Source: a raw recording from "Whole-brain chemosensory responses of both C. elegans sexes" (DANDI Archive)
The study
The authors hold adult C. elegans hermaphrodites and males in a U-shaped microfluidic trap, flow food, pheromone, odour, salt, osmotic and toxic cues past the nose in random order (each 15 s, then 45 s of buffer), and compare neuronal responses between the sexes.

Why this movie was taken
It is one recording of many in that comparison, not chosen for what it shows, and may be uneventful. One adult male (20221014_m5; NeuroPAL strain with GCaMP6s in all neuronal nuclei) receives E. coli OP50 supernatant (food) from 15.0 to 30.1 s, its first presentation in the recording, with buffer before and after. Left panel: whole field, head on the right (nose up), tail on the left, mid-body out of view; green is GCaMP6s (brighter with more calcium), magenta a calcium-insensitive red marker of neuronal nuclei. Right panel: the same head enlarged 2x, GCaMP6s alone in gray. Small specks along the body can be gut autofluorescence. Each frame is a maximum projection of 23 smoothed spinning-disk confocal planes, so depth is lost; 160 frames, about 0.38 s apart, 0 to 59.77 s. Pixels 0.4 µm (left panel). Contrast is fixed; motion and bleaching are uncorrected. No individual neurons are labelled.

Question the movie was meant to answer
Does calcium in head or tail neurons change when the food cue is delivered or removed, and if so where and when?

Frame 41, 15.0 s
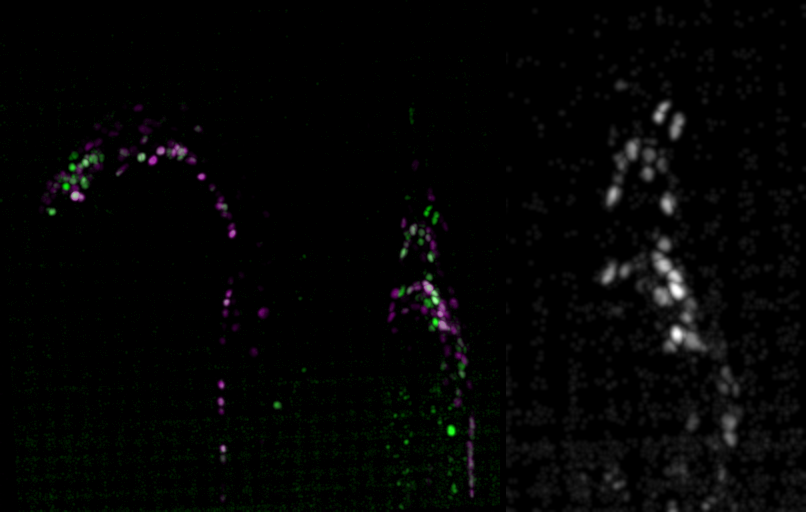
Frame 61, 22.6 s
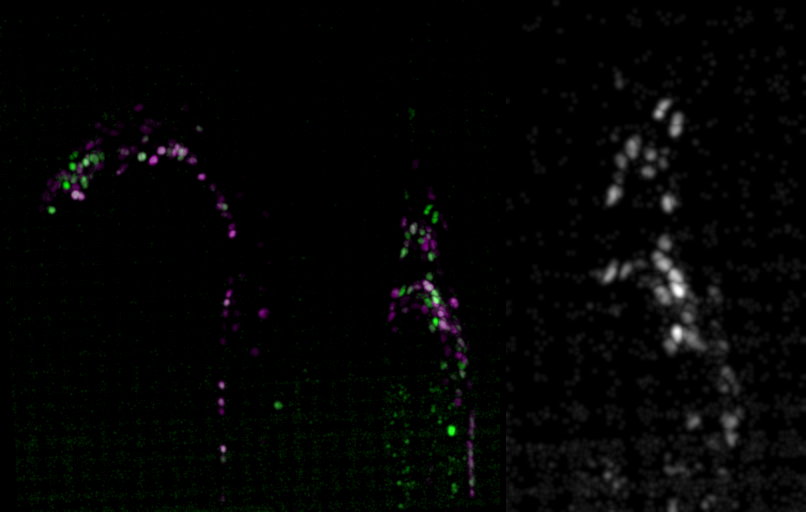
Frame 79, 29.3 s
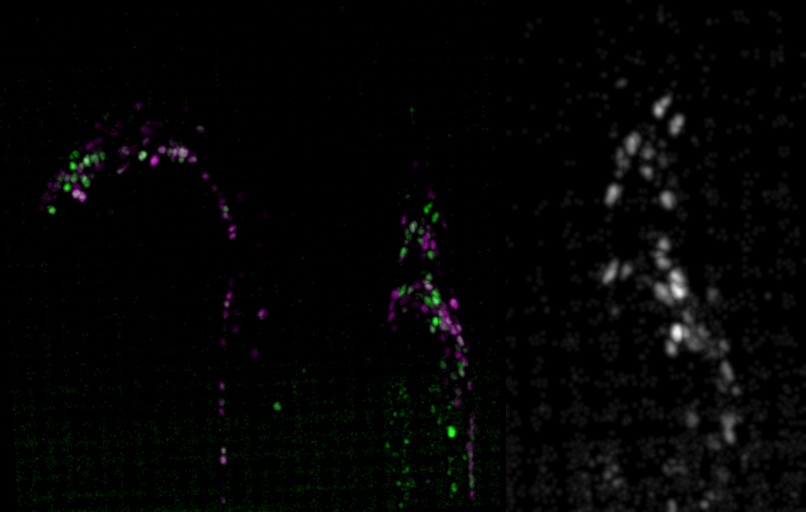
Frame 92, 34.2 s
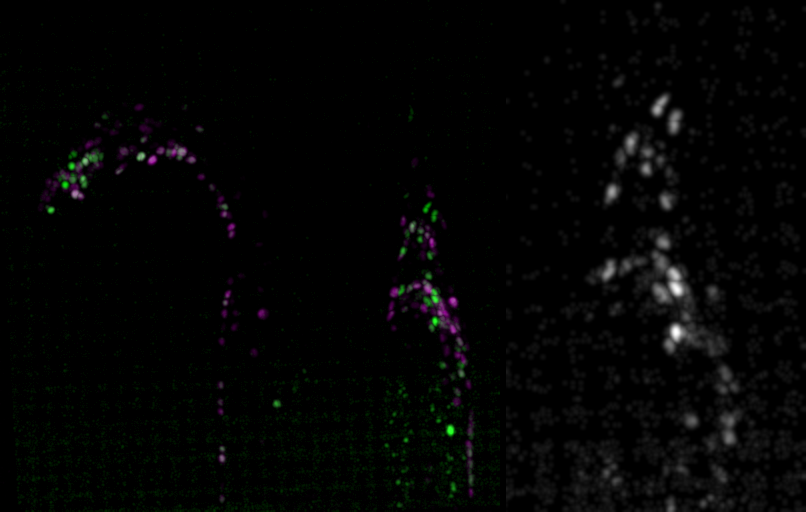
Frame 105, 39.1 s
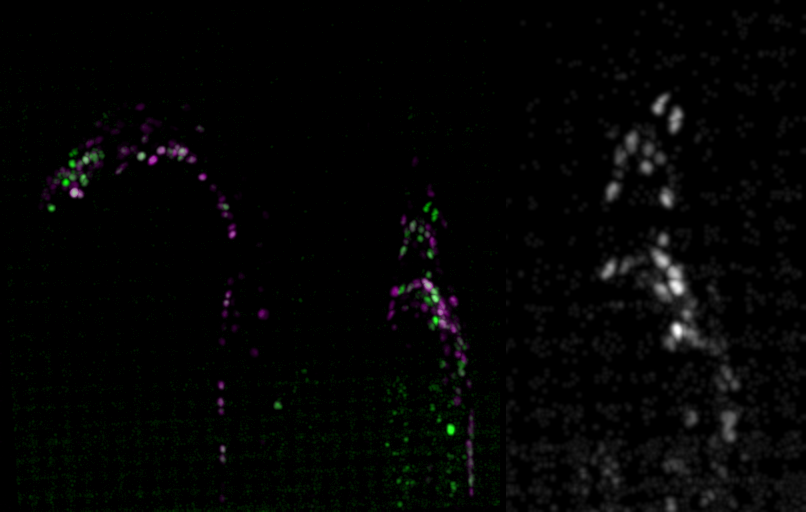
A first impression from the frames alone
Almost silent anterior neurons switch on and off with food, with matching lags and little adaptation. Seen: the nuclei are near background at 15.0 s, start to rise at about 16 s, are half-risen at 17.3 s and on a plateau from about 19 s. They start to fall at about 30.5 s, are half-fallen at 32.3 s and silent by about 39 s, while neighbours stay steady. They take no part in the network switches at about 4, 25, 35 and 50 s. Known: textbook food cells such as AWA and AWC lie in the lateral ganglia behind the nerve ring and often adapt or rebound. Inference: a tonic, step-like sensor in front of the ring could be BAG, URX, IL2, a CEP or a pharyngeal neuron, and could report a tonic property of the supernatant (carbon dioxide, oxygen, pH, osmolarity) rather than a food odour. The change shows mainly in the nominal marker channel, so identity and channel both need checking.

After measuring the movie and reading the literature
Quiet front-of-head worm neurons switch on with food
In this male worm, one or two almost silent nerve-cell nuclei at the front of the head brighten many-fold about two seconds after food liquid arrives and dim about two seconds after it leaves; a similarly placed nucleus did so in the one other food male and in one hermaphrodite given a strong odour, so this is probably an ordinary sensory response and not a food-only signal.

A worm's sensory neurons must report when food arrives and leaves. In this one male and one presentation, 2 neighbouring peaks among 20 in the anterior cluster do so with unusual clarity. They sit at the inner rear of the cluster, in front of what I take to be the nerve ring. The main one is barely above background at rest, starts to rise 1.2 s after the valve opens, is half-risen at 2.2 s, holds a plateau roughly 17-21 times its resting level and is half-fallen about 2 s after food leaves. Eight neighbours do not step, drift is slow and corrected, and no frame is clipped. Depth projection could merge cells but would not easily make a reversible, valve-locked step; planes could not be checked.

The tests that would settle identity, channel and repeatability could not be run: no NeuroPAL colours, raw channels or later presentations are available.

The signal is almost wholly in the channel labelled as a calcium-insensitive marker. The labels are probably exchanged. Over six movies, 101 of 284 head nuclei change more than twofold in magenta against 58 in green, 47 of them shared, and magenta fluctuates about three times more in the stillest movies. But 11 nuclei change in green only, this movie alone is weak evidence (22 against 17), two movies show slightly higher median green variability, and the green copy in this worm is far fainter than constant bleed-through predicts.

In the other food male, 1 similarly placed nucleus rises about sixfold at 2.0 s but sags to 0.59 while food is present. In one hermaphrodite given isoamyl alcohol, 1 rises about twelvefold at 2.3 s, clipped. One buffer, one copper and one salt movie show no comparable step. Sex and cue are therefore confounded, and position does not prove that the cells are the same.

The first interpretation is only partly supported. Matching lags recur across cues, so they mostly reflect delivery and the indicator. Low adaptation is not general. A supernatant-only property is less likely, and a simple salt or osmotic sensor is not favoured. A non-amphid sensory neuron remains plausible. BAG is a guess, from position and its published ON responses to 1-octanol and sustained responses to carbon dioxide; pharyngeal neurons are alternatives.

The source paper could not be opened. Bacteria-driven ON sensory neurons are already described by whole-head imaging. What is seen is a real, clear fluorescence step; its cause, cell and mechanism are untested. I regard it as a new example of a known kind, with a useful warning about channel labels.

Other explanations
1. Motion, focus or display artefact. The movie is a depth projection, so a bright nucleus moving into the maximum could mimic a rise; but all planes are projected, neighbours do not step, the change is reversible and valve-locked, and similar steps occur in 2 other worms. Plane tracking was not possible. About 4%.

2. Valve, pressure or flow transient. Against: 0 of 1 buffer-switch movies shows it. That control is one hermaphrodite, so mechanosensation in males is not excluded. About 5%.

3. Fluorescence of the stimulus itself. Against: confined to one or two nuclei. Under 2%.

4. Food-specific or tonic supernatant property (CO2, O2, pH, osmolarity), the first reader's reading. For: BAG stays active in high CO2. Against: a similar nucleus steps to isoamyl alcohol, and 450 mM NaCl, a large osmotic step, gives no comparable jump. About 20%; it survives if the h6 nucleus is another cell.

5. Pharyngeal neuron sensing ingested liquid. For: NSM is activated by bacterial polysaccharides; I3 gives tonic cation responses. Against: does not readily explain isoamyl alcohol; no I3-like step with NaCl. About 20%.

6. Coincident spontaneous event. Against: both edges match in 3 movies, and T1 is silent outside the stimulus. About 1-2%.

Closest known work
Nearest opened: PMC13690342 (passages). Whole-network imaging of 1-octanol; BAG and ASH show strong consistent ON responses to 30 s pulses. Same: liquid pulses, ON response of a non-amphid sensory neuron to an alcohol. Differs: odour, neurons identified, no food supernatant in the passages read.

PMC13661047 (passages): bacterial pulses in whole-head imaging; an ON sensory cluster with maximal responses within 15 s. Same: food-locked ON neurons. Differs: passages read do not name BAG or NSM.

PMC3115024 (passages): BAG calcium peak then plateau in high CO2, falling on removal. Differs: gas stimulus.

PMC12425002 (passages): NSM activated by E. coli polysaccharides. Differs: ingestion.

PMC12087990 (passages): tonic I3 responses to cations, not osmolarity. Differs: no matching step in the NaCl animal here.

PMC4321290 and PMC9995075, ids recalled from memory, are not in the open collection, so untested.

Left as new: only the unidentified anterior position and the food-supernatant plus isoamyl alcohol pairing, each from one or two animals.

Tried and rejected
- Motion or drift as the cause: registered, neighbours measured.
- Clipping as the cause of the flat plateau: rejected for m5 (0 clipped frames), accepted for h6 (34 frames).
- Food specificity as a firm claim: weakened by isoamyl alcohol.
- Little adaptation as a general property: rejected by m8, 0.59.
- Simple salt or osmotic detector: no comparable step with NaCl.
- Constant bleed-through as proof of exchanged channels: slopes differ between m5 and m8/h6, so confidence was lowered.
- Window max/min channel comparison confounded by motion; redone in checks.
- A sorted-pixel T1 trace mixed in neighbours (5.2, 16.1, 2.9); not used.

